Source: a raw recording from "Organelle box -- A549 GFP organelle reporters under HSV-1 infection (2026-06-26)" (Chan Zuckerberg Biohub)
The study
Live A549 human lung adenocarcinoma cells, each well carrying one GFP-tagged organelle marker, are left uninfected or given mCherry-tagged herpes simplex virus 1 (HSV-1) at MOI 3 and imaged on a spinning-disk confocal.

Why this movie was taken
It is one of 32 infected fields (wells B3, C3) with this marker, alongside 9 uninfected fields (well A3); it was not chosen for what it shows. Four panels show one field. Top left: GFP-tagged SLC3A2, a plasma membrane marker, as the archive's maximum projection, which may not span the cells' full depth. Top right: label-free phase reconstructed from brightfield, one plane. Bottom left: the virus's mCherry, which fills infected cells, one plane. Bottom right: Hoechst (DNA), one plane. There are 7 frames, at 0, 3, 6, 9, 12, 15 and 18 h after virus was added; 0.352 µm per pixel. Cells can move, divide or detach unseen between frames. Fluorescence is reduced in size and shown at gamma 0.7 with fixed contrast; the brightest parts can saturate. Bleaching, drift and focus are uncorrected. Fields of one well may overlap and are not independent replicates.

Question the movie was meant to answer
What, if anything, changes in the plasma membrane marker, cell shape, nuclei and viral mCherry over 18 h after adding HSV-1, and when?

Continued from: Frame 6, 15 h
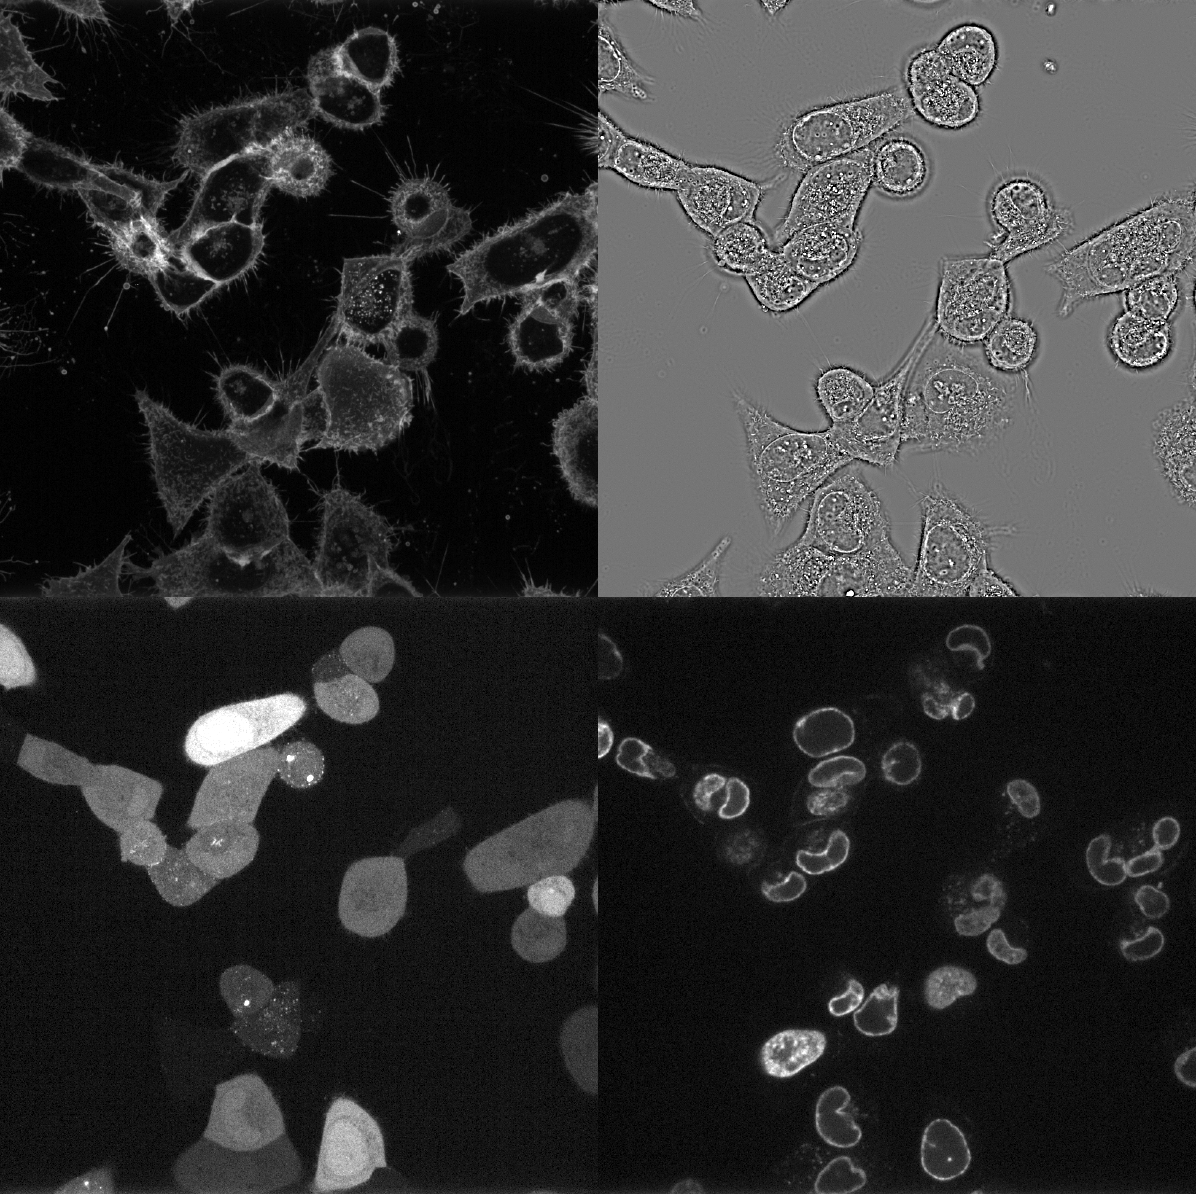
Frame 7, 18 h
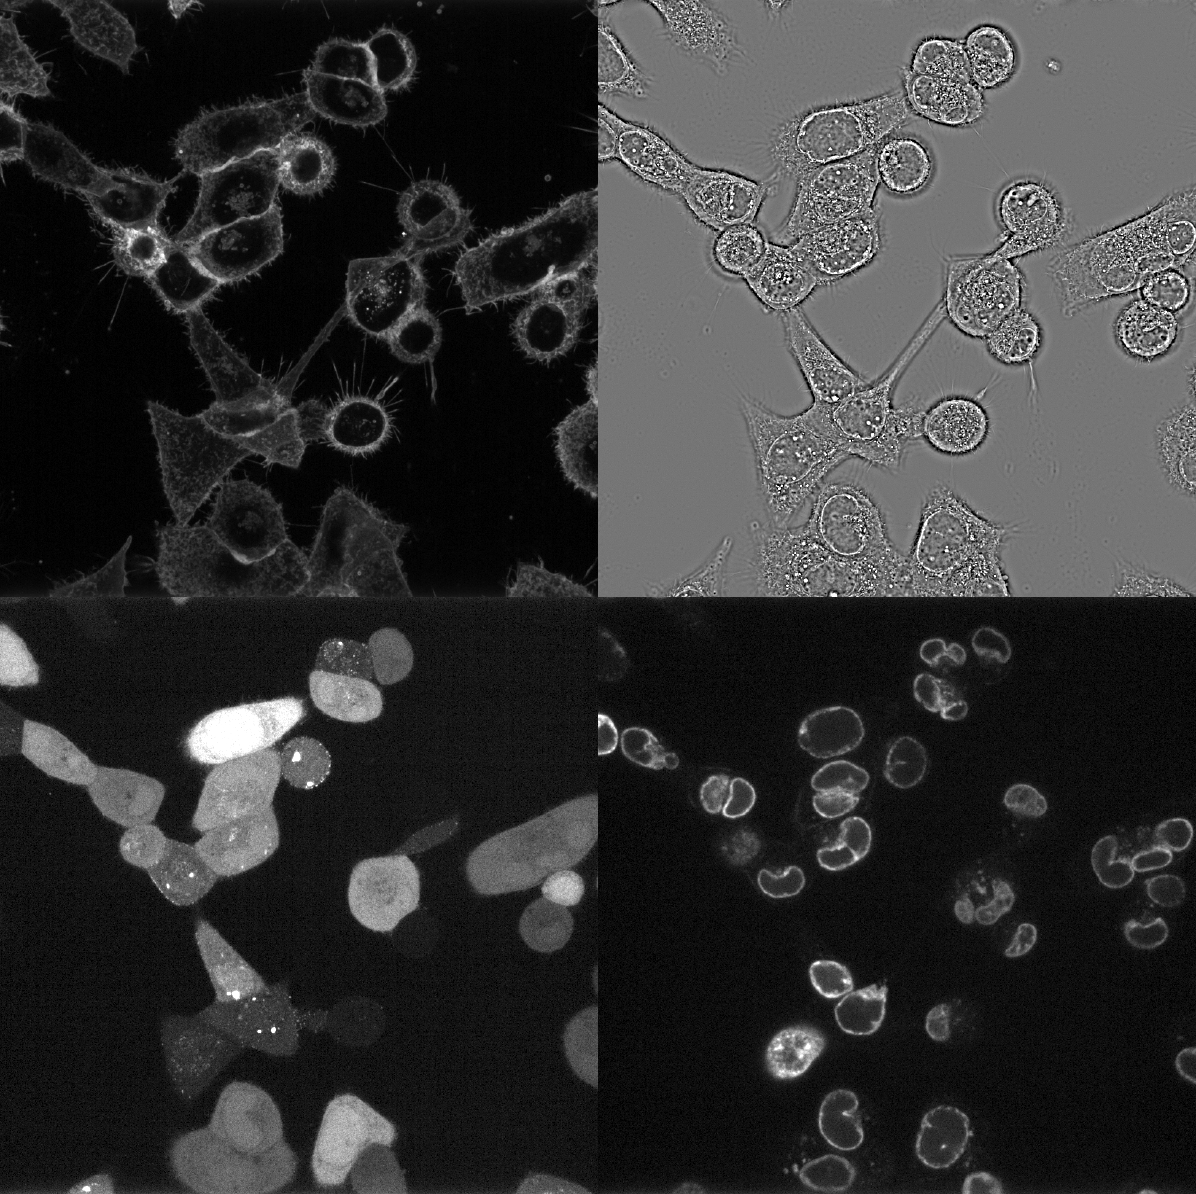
HSV-1 expression has reached nearly every cell, including the late ones. The coarse-chromatin flat cell now has clear, grainy mCherry, with its chromatin clumped around dark voids. The last filled-nucleus cell has rounded into a ball on retraction fibres with only faint mCherry, so contraction came about as early as detectable reporter. Its nucleus looks about half the area it had at 15 h, though rounding may have shifted it out of focus.

Re-spreading continues among infected cells. The rounded neighbour appears to have flattened into a wedge reaching the chain, while its mCherry rose and its nucleus became a wider, hollow oval. An infected cell can therefore probably still rebuild adhesions.

The merged body keeps two abutting nuclei and even mCherry, and the large cell at the sheet's edge again seems to contain several, supporting fusion without proving it. SLC3A2 still outlines intact cells and their contacts, but it is dimmer than at 3 h, by about a quarter in its brighter membranes, while uninfected fields change much less. So 18 h brings extensive remodelling and a modest loss of marker signal, but no obvious lysis.

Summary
HSV-1 delivers its genome to the nucleus, expresses genes and replicates there while remodelling the cell around it. In this field the cells responded out of step. At 0 h, A549 cells formed a spread sheet with filled oval nuclei and no mCherry. Two cells showed faint reporter at 3 h, about nine at 6 h, 12 at 9 h, 20 at 12 h, nearly 30 at 15 h, and nearly all at 18 h. The late cells may have received little virus, stalled, or been infected by neighbours.

Contraction began in a few cells by 3 h and had broken up the sheet by 6 h, leaving retraction fibres; cell cover fell from about 88% at 3 h to 54% at 6 h and 33% at 18 h. Many cell–cell contacts outlasted spreading. Rounding was reversible: two infected cells had re-spread by 9 h, and others followed by 15 and 18 h. Hoechst moved to nuclear rims and crescents, clearly from 6 h and in most nuclei by 15 h, as replication compartments push chromatin outward in other work (PMC6832731). SLC3A2 still outlined cells at 18 h, without obvious lysis.

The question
Timing is clearest for mCherry: faint at 3 h, convincing at 6 h and nearly universal at 18 h. Shape changes first at 3 h and dramatically by 6 h, when most cells lack visible reporter. Hollow nuclei are clear from 6 h and predominate at 15 and 18 h. SLC3A2 shifts from a flat sheet's outline to rings, contacts and fibres by 6 h, largely following cell shape, with internal patches from 9 h. Its brighter membranes dim by about a quarter from 3 to 18 h. In two uninfected fields no mCherry appeared, nuclei stayed filled, the sheet closed up to about 90% cover or more, and SLC3A2 changed much less; two other infected fields, one in another well, also broke up and dimmed. Contraction is therefore linked to adding virus, though the inoculum rather than replication could start it. Single-plane nuclei, the partial projection and 3 h gaps limit nuclear size, marker level and cell tracking.

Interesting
1. Some nuclei remodel before reporter is clear; a central flat cell's nucleus hollowed by 12 h, when its mCherry was barely detectable, ahead of clear signal at 15 h. Visible reporter may lag replication. Moderately sure; one late cell instead rounded with only faint mCherry. Test by imaging ICP4 or ICP8 every few minutes, with and without a viral polymerase inhibitor.

2. From 9 h, several infected cells hold SLC3A2 patches inside the cell, some within the concavity of an indented nucleus. Similar patches occur in another infected well and only rarely in uninfected cells. They could be Golgi or endosomal protein near a viral assembly site. CD98 is recruited to the nuclear membrane during egress in other work (PMC8146395), but no SLC3A2 rim around nuclei is evident here. Moderate confidence in the patches, low in their identity, because a projection can place surface folds over the interior. Test with z-stacks, Golgi, endosome and glycoprotein stains, and surface-label uptake.

3. The merged body beside the punctate cell keeps two nuclei and even mCherry, without an SLC3A2 boundary, from 12 to 18 h; at 9 h its presumed partners were separated by SLC3A2 and differed about ninefold in mCherry. This suggests glycoprotein-driven fusion. Moderately sure; overlap remains possible. Test by mixing cells with two cytoplasmic dyes, with and without gB-blocking antibody.

